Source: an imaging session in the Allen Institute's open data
# Strong gratings quiet most interneurons in upper visual cortex, and a few deep cells do the opposite

Inhibition is often pictured as rising with the stimulus, so that the harder the eye drives the cortex, the harder the inhibitory cells push back. In this mouse, most inhibitory neurons in the upper layers of primary visual cortex did the reverse. While the animal sat still, they were most active in front of a lasting grey screen or a barely visible pattern. Nearly four in five became quieter as a pattern gained contrast, and when the pattern also moved fast, the population sank to the bottom of its range.

Thirteen cells, all deeper than 200 µm, ran against this tide. They were most active for the very stimulus that quieted their neighbours most. A second division cut across the visual one: most interneurons rose with the mouse's movements, but about one in five fell, and took some 20 seconds to return. Which interneurons are active here therefore depends on the contrast and speed of the image, and on how long the animal has been at rest.

## The circuit and the experiment

Cortical interneurons release the transmitter GABA and fall into a few families. Parvalbumin (PV) cells mainly inhibit the cell bodies of excitatory neurons. Somatostatin (SST) cells inhibit dendrites and also other interneurons. VIP cells mainly inhibit SST cells, Lamp5 cells spread slow inhibition near the surface, and Sncg cells form a small fifth family. Here all families were targeted together with the calcium indicator jGCaMP8s. No cell's family is known, and excitatory neurons were not recorded.

A two-photon microscope followed 627 interneurons in a 400 µm wide column, at eight depths from 38 to 284 µm, about eleven times a second. These depths span layer 1 and layer 2/3. Cells that appeared at two depths are counted once. Activity is given as ΔF/F, the fractional rise of a cell's fluorescence above its low baseline, so zero means near the bottom of its range and need not mean silence.

The mouse, a female of four and a half months, had no task. For an hour she watched 1,093 drifting striped patterns, called gratings, each lasting two seconds and followed by one second of grey. In one kind of block, contrast varied from 5 to 80% at a slow drift of one cycle per second (1 Hz). In the other, contrast stayed at 80% and drift varied from 1 to 15 Hz. Each grating's level was inferred from its logged number and the responses. Each block ran twice, with six minutes of grey in the middle. She ran on her wheel only 3% of the time and was still for 74% of the gratings. Visual responses below come from those still trials unless stated otherwise.

## Most interneurons fall with contrast, and fall further with speed

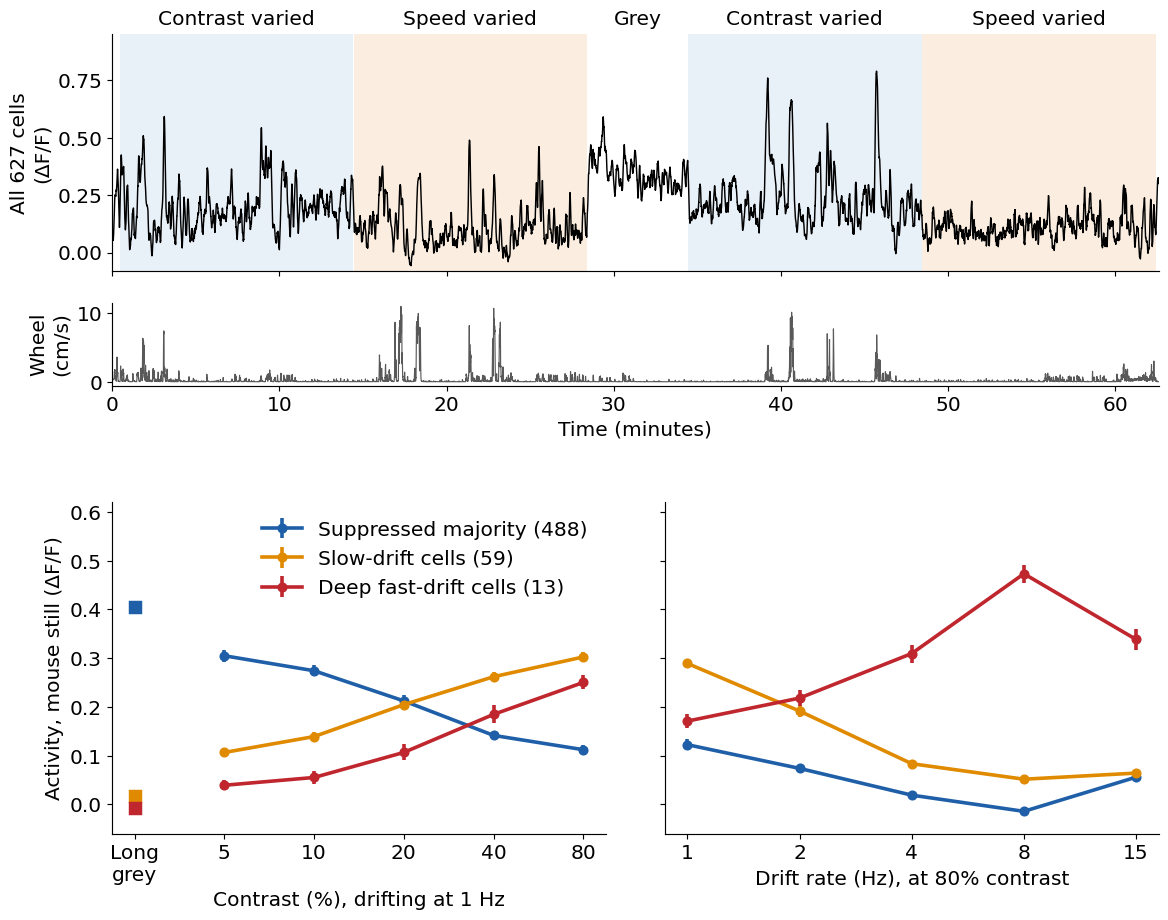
The upper trace shows the whole population through the hour, with a plateau during the long grey period. Mean activity was 0.34 on that grey screen, 0.27 during the faintest gratings and 0.14 at 80% contrast. Faster drift lowered it further, to 0.01 at 8 Hz, which corresponds to stripes sweeping past at 200 degrees per second. At 15 Hz it recovered a little, to 0.07.

In all, 488 cells (78%) were reliably less active at high contrast than at low contrast. This suppressed majority made up 69 to 85% of the cells at every depth, and 391 of them reached their minimum at 8 Hz. Cells identified as suppressed in one half of the hour behaved the same way in the other half 99% of the time, while shuffled contrasts almost never produced any. A strong slow grating did briefly excite about half of them, at around 0.4 seconds, before they fell.

Drowsiness or fading of the indicator is an unlikely explanation, because the gratings were mixed at random within each block. The suppression was also at least as large when the mouse moved: on those few trials activity fell from 0.45 for faint gratings to 0.07 for 8 Hz ones. Nor was it created by subtracting the glow of the surrounding axons and dendrites, the neuropil, since it was still more widespread in the uncorrected signals. The grey plateau is the least secure number, because it happened once and the mouse may have been more alert then.

Suppression by contrast is known for VIP cells, which prefer faint gratings while SST cells prefer strong ones (Millman and colleagues, eLife, 2020). But VIP cells are a minority of interneurons and can hardly account for 78% at all depths. Another survey found that gratings mainly excited every family except Sncg (Bugeon and colleagues, Nature, 2022), so suppression this broad may not be typical. One reading is that the whole local network loses excitation. In mouse cortex, even without a stimulus, interneurons depend so heavily on their excitatory neighbours that driving them harder can end up lowering their own firing (Sanzeni and colleagues, eLife, 2020). A strong grating may quiet those neighbours and so withdraw that support.

## The cells that answer strong gratings divide by speed

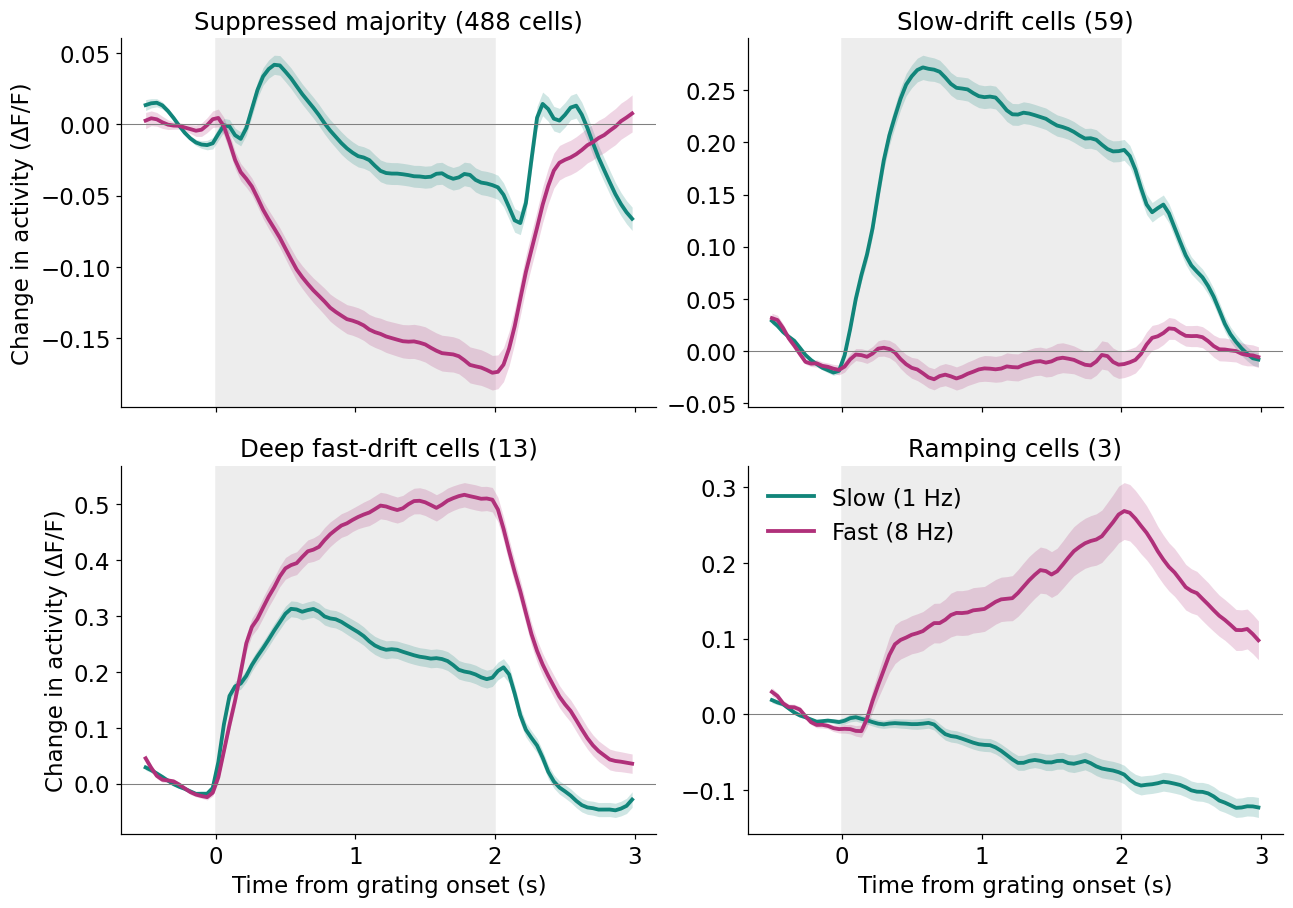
The panels show four sets of cells during slow and fast gratings of equal contrast, with the grating period shaded. Fifty-nine cells (9%) behaved as conventional visual neurons. They were nearly inactive on grey and climbed from 0.11 to 0.30 as contrast rose, although only about a third clearly did so without neuropil correction. They occurred at every depth, and 50 of them distinguished between directions of drift. Yet they answered mainly slow motion, falling to 0.05 at 8 Hz. These slow-drift cells cannot explain the suppression by fast gratings, because they drop out just where it is deepest.

The thirteen deep fast-drift cells are better candidates. They too were nearly inactive on grey and grew with contrast, but speed nearly tripled their activity, from 0.17 at 1 Hz to 0.47 at 8 Hz. Eleven peaked at 8 Hz and two at 4 Hz. They lay between 212 and 284 µm, where they made up 6% of the interneurons. Only two of the 395 shallower cells met the same standard, and one of those was weak. The deep cells cared little about the orientation of the stripes, and they fluctuated as a team, with a mean correlation of 0.47 between pairs once the average response was set aside, against 0.28 for other cells at those depths.

Across the ten combinations of contrast and speed, their activity was almost a mirror image of the majority's (correlation −0.94). That partly follows from choosing cells that prefer 8 Hz, but the reversal at 15 Hz does not. They also reached half their response in about 0.2 seconds, while the majority took about 0.5 seconds to fall halfway. Calcium signals rise faster than they fall, however, so this order does not prove that one causes the other.

The neuropil dims during fast gratings, and subtracting it can flatter a faint cell. All thirteen did brighten at 8 Hz before any correction, on average by 10% while their surroundings dimmed by 5%. But only six still clearly preferred 8 Hz to 1 Hz. Those six are the secure core, and they mirror the majority nearly as well (−0.89). On repeats of the same fast grating, a larger response in the deep cells went with a lower majority (−0.52), but this link vanished in the uncorrected signals (−0.05) and was weak at 8 Hz itself. It does not establish direct inhibition.

Broad orientation tuning, a liking for strong patterns and a position low in layer 2/3 would fit SST cells, though they do not exclude PV cells. My guess is that these are the uppermost members of a larger SST population lying below the imaged depths, and that this population inhibits both the excitatory cells and the other interneurons above it. Alternatively, both groups may simply inherit opposite signals from the thalamus or layer 4.

## Three shallow cells ramp up during fast motion

The last panel of that figure shows the oddest cells in the column. Three neurons at 118 to 154 µm were active on grey and were turned down by strong slow gratings, as the majority were. Fast gratings, on average, had the opposite effect. After about 0.2 seconds their signal stepped up, and it climbed until the grating ended. At 8 to 15 Hz the three cells rose by 0.07 to 0.37 when the mouse was still and by 0.55 to 0.84 when she moved. One cell dominates the plotted average. At rest the other two generally stayed below their grey-screen level, and one of them rose only after neuropil correction.

Orientation mattered as well as speed. Fast drift along one axis, the same for all three, raised them by 0.20 to 0.79 in the still mouse, whereas fast drift along another lowered them by about 0.1. This difference appeared in each cell in both halves of the hour. Although 160 to 410 µm apart, the cells fluctuated together (correlations of 0.62 to 0.86), but the weaker two also correlated above 0.6 with dozens of other interneurons.

They could be a rare subtype, perhaps of VIP cell, that combines an arousal input with a visual input for fast motion along one axis. The ramp might reflect gradual release from a neighbour's inhibition, or just calcium accumulating during steady firing. Three cells picked out by inspection can only suggest such a type.

## Suppression outlasts the grating

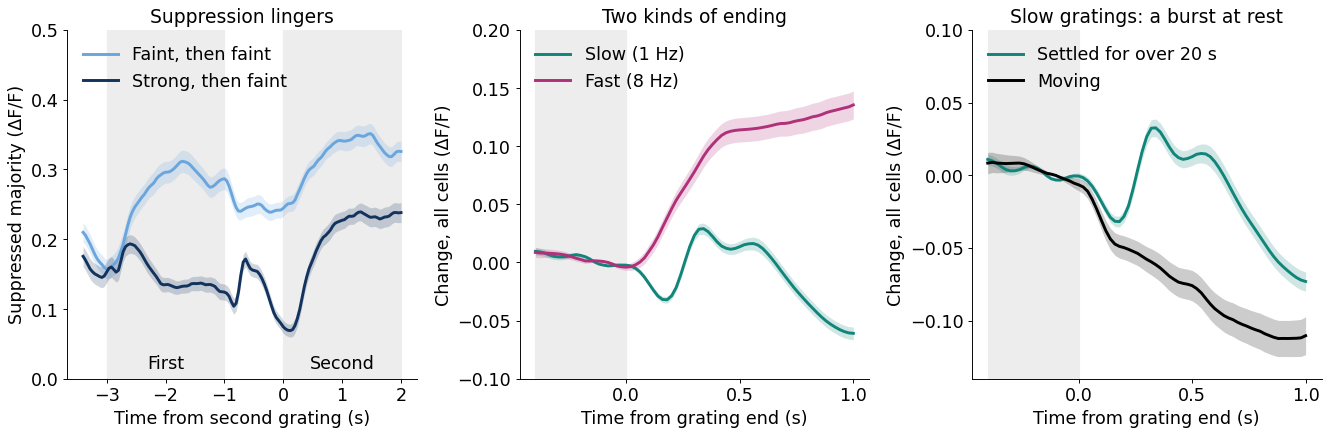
The left panel shows that the majority carry a trace of the previous stimulus. After a strong slow grating their signal sank still lower, to 0.07 by the end of the one-second gap, against 0.24 after a faint one. During a faint grating it was 0.33 if the preceding grating had also been faint, but 0.23 if it had been strong. Overall, the previous grating's contrast had about 60% as much influence on the signal as the contrast currently on the screen. Gratings two to four places back, shown 6 to 12 seconds earlier, each had 15 to 20% as much. The contrast of the grating still to come had none, as expected.

Much of this memory may lie in calcium rather than in firing, because the signal takes roughly a second to fade. Allowing for that cuts the previous grating's influence from 60% to between 10 and 40%, depending on the decay assumed. The dip that follows the grating is a new fall, however, and the older gratings keep about 10 to 15% each. The cells thus seem to be held down strongly for about a second and weakly for about ten. Contrast adaptation in their inputs, or a slow form of inhibition, could be responsible.

Occasionally a grating was left out, and the recovery could run its course. The majority then climbed from 0.14, late in the usual one-second gap, to 0.35 three to four seconds after the last grating. They rose in 17 of 18 such gaps with the mouse at rest.

The brief grey between gratings is therefore not a resting state for these cells. Measured against that gap, 81% of all cells appear to be excited by a 5% grating, but part of the rise is probably recovery from earlier suppression. Some is real visual drive, since activity during faint gratings ranged from 0.20 to 0.34 with the direction of drift.

## Slow and fast gratings end differently

The middle panel shows what happens when the stripes vanish. After an 8 Hz grating the population began to rise within about 0.1 seconds and gained 0.14 over the next second, as though a brake had been released.

A strong slow grating ended in a stereotyped sequence. Activity first dipped, reaching a trough at 0.18 seconds. It then jumped to a peak at 0.34 seconds, made a smaller second peak near 0.55 seconds, and sank below where it had started. The peak times agreed within about 0.02 seconds across all four blocks. The burst involved 72% of the cells and needed contrast, being negligible at 20% and below.

It also depended on the animal's state, as the right panel shows. The jump from trough to peak averaged 0.065 when the mouse had been settled for more than 20 seconds (166 trials) and 0.039 when she had moved more recently (121 trials). While she was moving it was absent (44 trials). The initial dip remained in all three conditions.

The spacing of the peaks corresponds to 4 to 5 Hz. Visual stimuli are known to evoke a 3 to 5 Hz rhythm in mouse visual cortex (Einstein and colleagues, Journal of Neuroscience, 2017), and that rhythm has been tied to the loop between thalamus and cortex (Nestvogel and McCormick, Neuron, 2022). Perhaps the sudden loss of drive silences this loop briefly, and in a resting animal it rebounds in a burst or two that sweep up most interneurons. The rhythm is near the limit of what this imaging rate can resolve, so the identification is tentative.

## Movement cells switch off in seconds, and rest cells return slowly

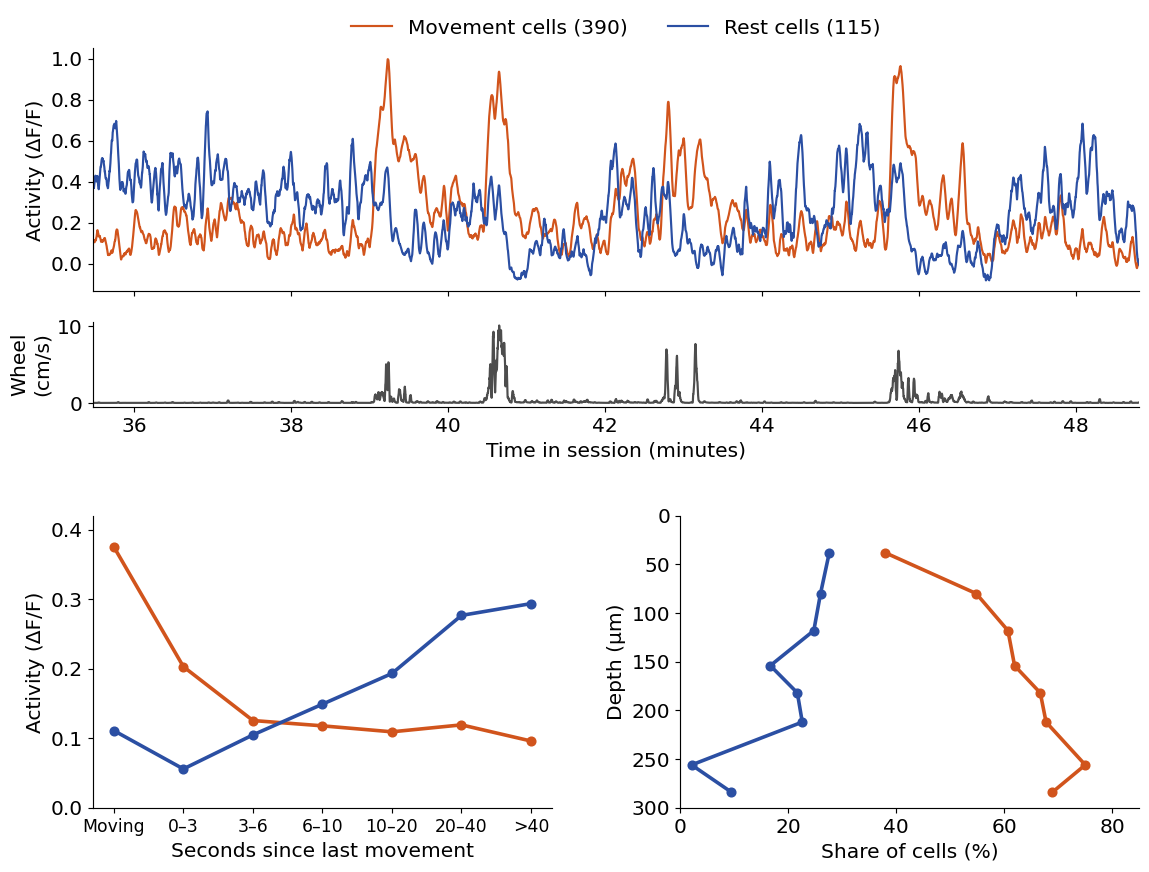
Apart from their visual responses, 390 cells (62%) rose with movement of the wheel, much of it fidgeting, and 115 (18%) fell, in each case beyond what a time-shifted record of movement would give. The two groups are the ends of a continuum, but each cell held its place on it, with a correlation of 0.91 between the two halves of the hour. The division is separate from the visual one: 76% of movement cells and 84% of rest cells were suppressed by contrast. All thirteen deep fast-drift cells were movement cells.

The groups ran on different clocks. Movement cells averaged 0.38 while the wheel moved and were back to 0.13 within three to six seconds of its stopping. Rest cells were lowest just after a movement, at 0.06. They reached 0.19 after 10 to 20 seconds and 0.28 only after 20 to 40 seconds, although they recovered sooner from small twitches. This slow climb appeared in 13 of 15 long pauses. For several seconds after a movement, then, both groups were low together. A shift of the brain under the microscope is an unlikely cause of so slow a recovery, and nearly all rest cells showed it without neuropil correction. Their fall during the movement itself is less secure, since only about half showed that uncorrected.

Rest cells were scarce at the bottom of the column. They made up 26% of interneurons in the top three planes, about 20% in the next three and 5% in the bottom two. They also acted together across the whole field: pairs correlated at 0.52 when less than 50 µm apart and still at 0.46 beyond 300 µm. A rest cell and a movement cell were nearly uncorrelated (0.04), even as close neighbours. The two groups are not simple antagonists, since their fastest fluctuations went up and down together (0.63 between the group averages). They may share a quick common input, or some background glow, while receiving opposite slow inputs.

Rest cells were also the strongest participants in the burst that follows a slow grating. Of these cells 94% joined it, with three times the amplitude of movement cells. Both the burst and the rest cells' activity grow as the mouse settles.

Bugeon and colleagues found a similar continuum among molecularly identified interneurons in this area. Cells favouring quiet, synchronised states included PV basket-like cells and some Lamp5 and SST subtypes, and they tended to express inhibitory receptors for acetylcholine. Cells favouring running, including most VIP cells, tended to express excitatory ones. A modulator that is released with movement and whose effects fade over tens of seconds would explain the slow return seen here. Without a record of the pupil or the modulator, that remains a guess.

## What this column suggests

This is one hour in one mouse that mostly sat still, viewing one width of stripe. Calcium may also under-report fast-firing PV cells. Within those limits, the firm result is that strong gratings lowered the activity of most upper-layer interneurons, most of all at 8 Hz, and that a small deep group rose at the same time.

A few very active cells with wide axons could outweigh many quiet ones. But the neuropil, in which only inhibitory cells' axons and dendrites should glow, dimmed by 3 to 7% at every depth during 8 Hz gratings, including layer 1, where many SST axons end. Inhibitory activity therefore seems to shrink overall, with what remains concentrated in a narrow group recruited by strong, fast patterns. If the deep cells are the cause, silencing them and their deeper relatives should remove the majority's trough at 8 Hz.

